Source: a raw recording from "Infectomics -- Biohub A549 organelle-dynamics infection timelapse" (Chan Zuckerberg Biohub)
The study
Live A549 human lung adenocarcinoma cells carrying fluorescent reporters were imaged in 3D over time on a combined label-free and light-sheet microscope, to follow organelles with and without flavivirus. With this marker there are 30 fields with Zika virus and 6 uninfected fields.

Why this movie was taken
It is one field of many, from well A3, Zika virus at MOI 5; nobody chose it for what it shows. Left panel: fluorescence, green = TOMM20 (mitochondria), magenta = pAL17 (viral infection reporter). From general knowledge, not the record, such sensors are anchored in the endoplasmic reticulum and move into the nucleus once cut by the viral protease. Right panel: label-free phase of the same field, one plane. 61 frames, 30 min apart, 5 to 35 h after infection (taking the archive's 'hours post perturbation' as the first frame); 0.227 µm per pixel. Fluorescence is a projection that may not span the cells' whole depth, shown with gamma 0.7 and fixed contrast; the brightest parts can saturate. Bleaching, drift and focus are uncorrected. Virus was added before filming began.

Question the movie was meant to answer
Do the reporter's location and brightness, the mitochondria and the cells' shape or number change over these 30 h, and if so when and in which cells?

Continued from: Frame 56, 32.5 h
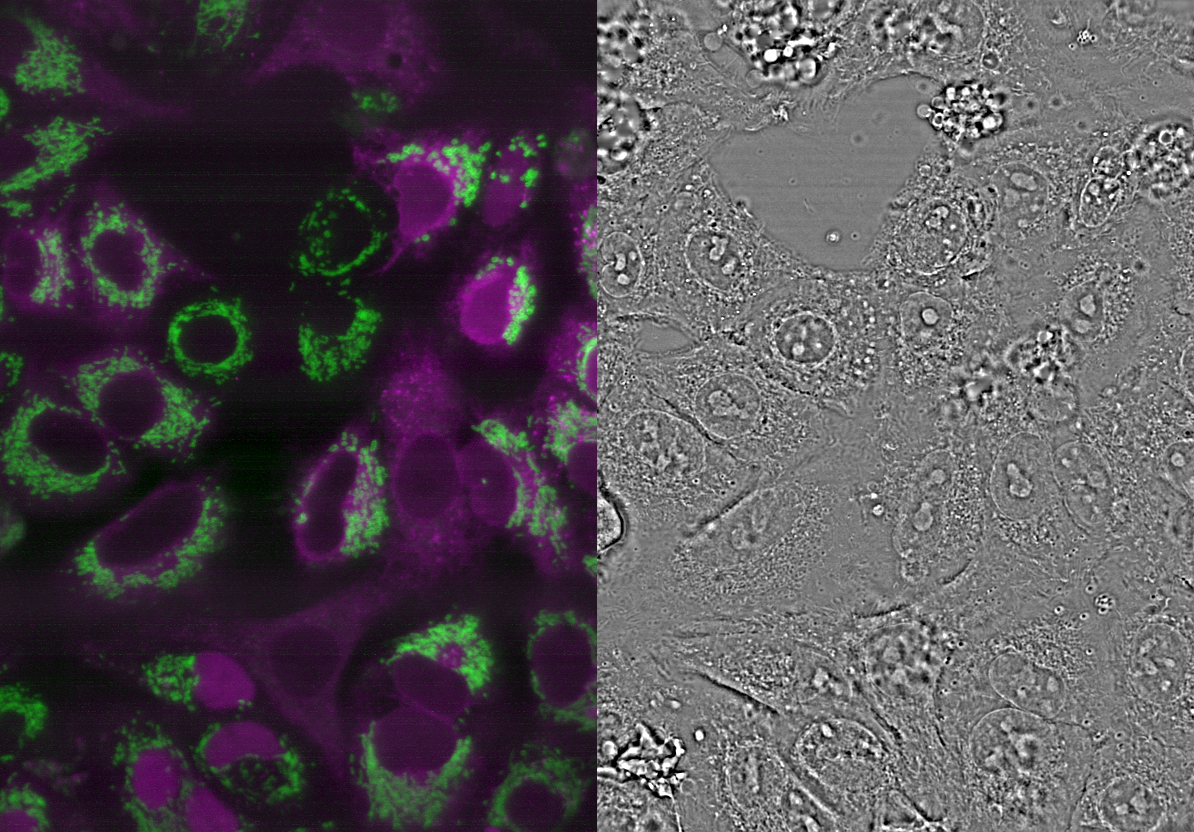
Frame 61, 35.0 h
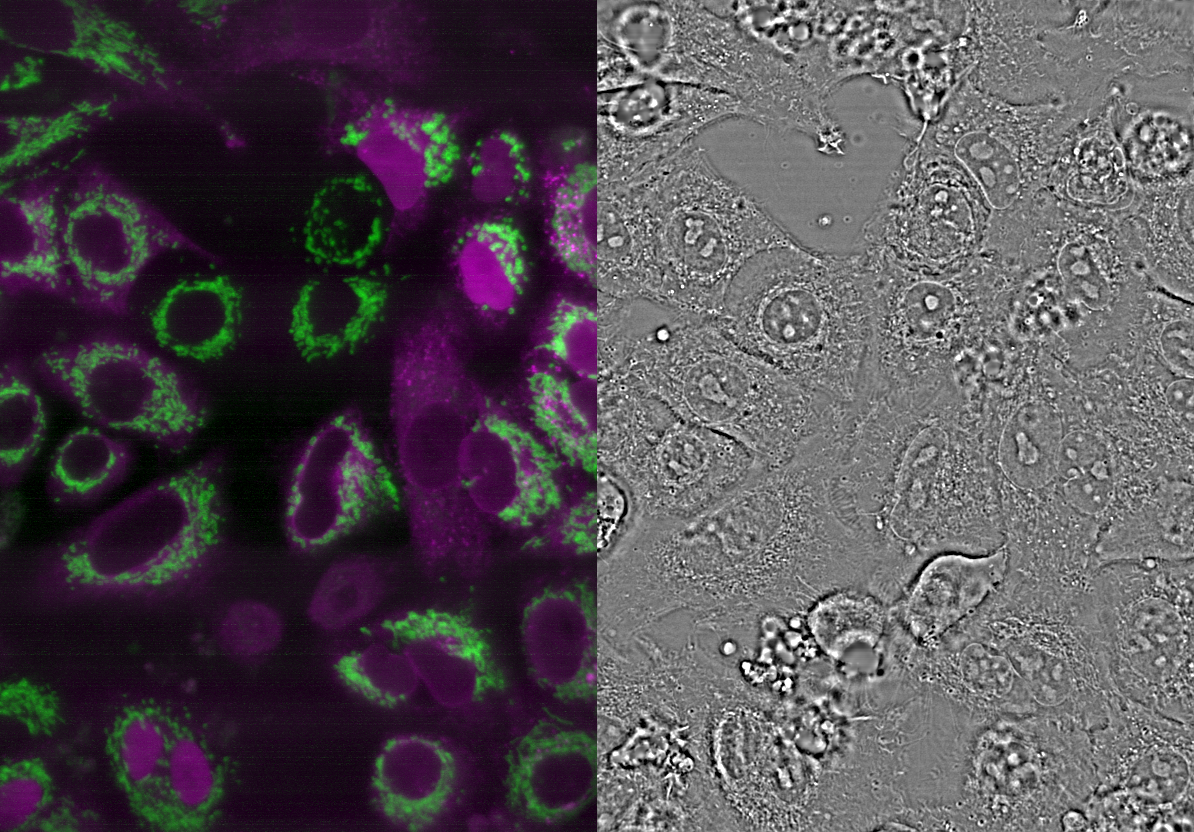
The reporter switch is completed in the two cells I followed as the 22 h daughters. The lower one's nucleus brightens further, to about 1.7 times its surroundings at 34.5 h, and its sister's fills more fully. Their mitochondria remain rounded grains, with the lower cell's packed band loosening, but this grain form predates the filling, so no order from cleavage to fragmentation can be read here. The lower-left cell with two nuclei supports separation more clearly: both nuclei are strongly filled at 35 h, yet it stays spread with tubular mitochondria. Two other filled lower-left cells collapse at about 33.5–34 h into bleb clusters with little fluorescence, probably apoptotic, after some 17 h with filled nuclei.

Division continues alongside death. A left cell and a lower-right cell with reporter-dim nuclei round up by 33.5 h, with retraction fibres and scattered mitochondria, and each has two daughters by 34–34.5 h. A TOMM20-poor cell contracts at 34.5 h and is two smooth bodies at 35 h, probably also dividing.

By the end, cells differ sharply: some switched cells are dead, others are intact, and the central lobed cell keeps its reporter rim. Uninfected wells show no such filled nuclei, so virus is the likely cause, though not proven cell by cell.

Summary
Zika virus makes its proteins and replicates on ER membranes, so an ER-anchored pAL17 sensor should send signal into the nucleus once viral protease cuts it, while TOMM20 shows how the mitochondria fare. At 5–8 h cells kept pAL17 on nuclear rims, perinuclear membranes and puncta, with thread-like mitochondria. Many divided: mitochondria broke into short pieces, were shared between daughters and regrouped. The top cell switched first, its nucleus overtaking its cytoplasm at about 9–10 h. The upper-left cell filled by 13 h, the large two-nucleus cell at about 14.5–15 h, the right-edge cell and its daughters at 14.5–16 h, the pair born at 9.5 h and two lower-left cells at about 17 h, another lower-left cell at 26 h and the 22 h daughters from 31 h. From 18.5 h cells collapsed into bleb clusters, probably by apoptosis. Filled cells died at 18.5, 21.5, 23, 25.5, 26.5, 30.5 and 34 h. Division continued to 34–35 h, and some cells never switched. Uneven initial infection, virus spread or different replication rates could explain this staggering.

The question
Yes, but not in step. The reporter moves to nuclei cell by cell from about 9–10 h; in two uninfected fields no nucleus filled in this way. Mitochondria follow no fixed order: they stayed thread-like in the top cell after it filled, and tubular in the late lower-left cell 9 h after its switch; those of the 22 h daughters were already rounded grains before theirs; and switched right-edge cells had beads. Most early rounding was mitotic, and one cell divided as its reporter was rising; collapse from 18.5 h reflects death, and blebbed bodies were rare in the uninfected fields. Division and death both change cell number, but cells cross the field edge, so I give no net count. Overall reporter brightness falls by about 60%, but it also falls by roughly 40–60% in uninfected fields, so dimming is mostly not a viral effect. Without death or viral markers, infection of each cell remains likely, not proven; pAL17-poor cells are unreadable, and at least one of them died.

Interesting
1. The delay from switch to death varies widely: about 4 h in the two-nucleus cell, 6 h in the 9.5 h pair, 11–12 h in the top cell, some 17 h in two lower-left cells, and one right-edge daughter was still intact after about 19 h. Other work finds that Zika delays apoptosis in A549 cells (PMC6912272), so cells may differ in how long that protection holds. I am confident in the spread, not its cause; a caspase reporter together with pAL17 would test it.

2. Sisters may share when they switch more than when they die. The 9.5 h pair switched and died together, and the 22 h daughters switched within hours, but one right-edge sister died at 25.5 h while the other survived to the end. Inherited viral load could set the switch. Confidence is low; comparing many sisters with unrelated neighbours would test it.

3. Nuclear lobing beside packed mitochondria is separable from the switch. The central lobed cell kept its rim to 35 h, and similar nuclei occur in uninfected wells, so lobing probably reflects crowding by organelles rather than protease. I am confident in the dissociation; staining for dsRNA, lamin and vimentin would show the cause.

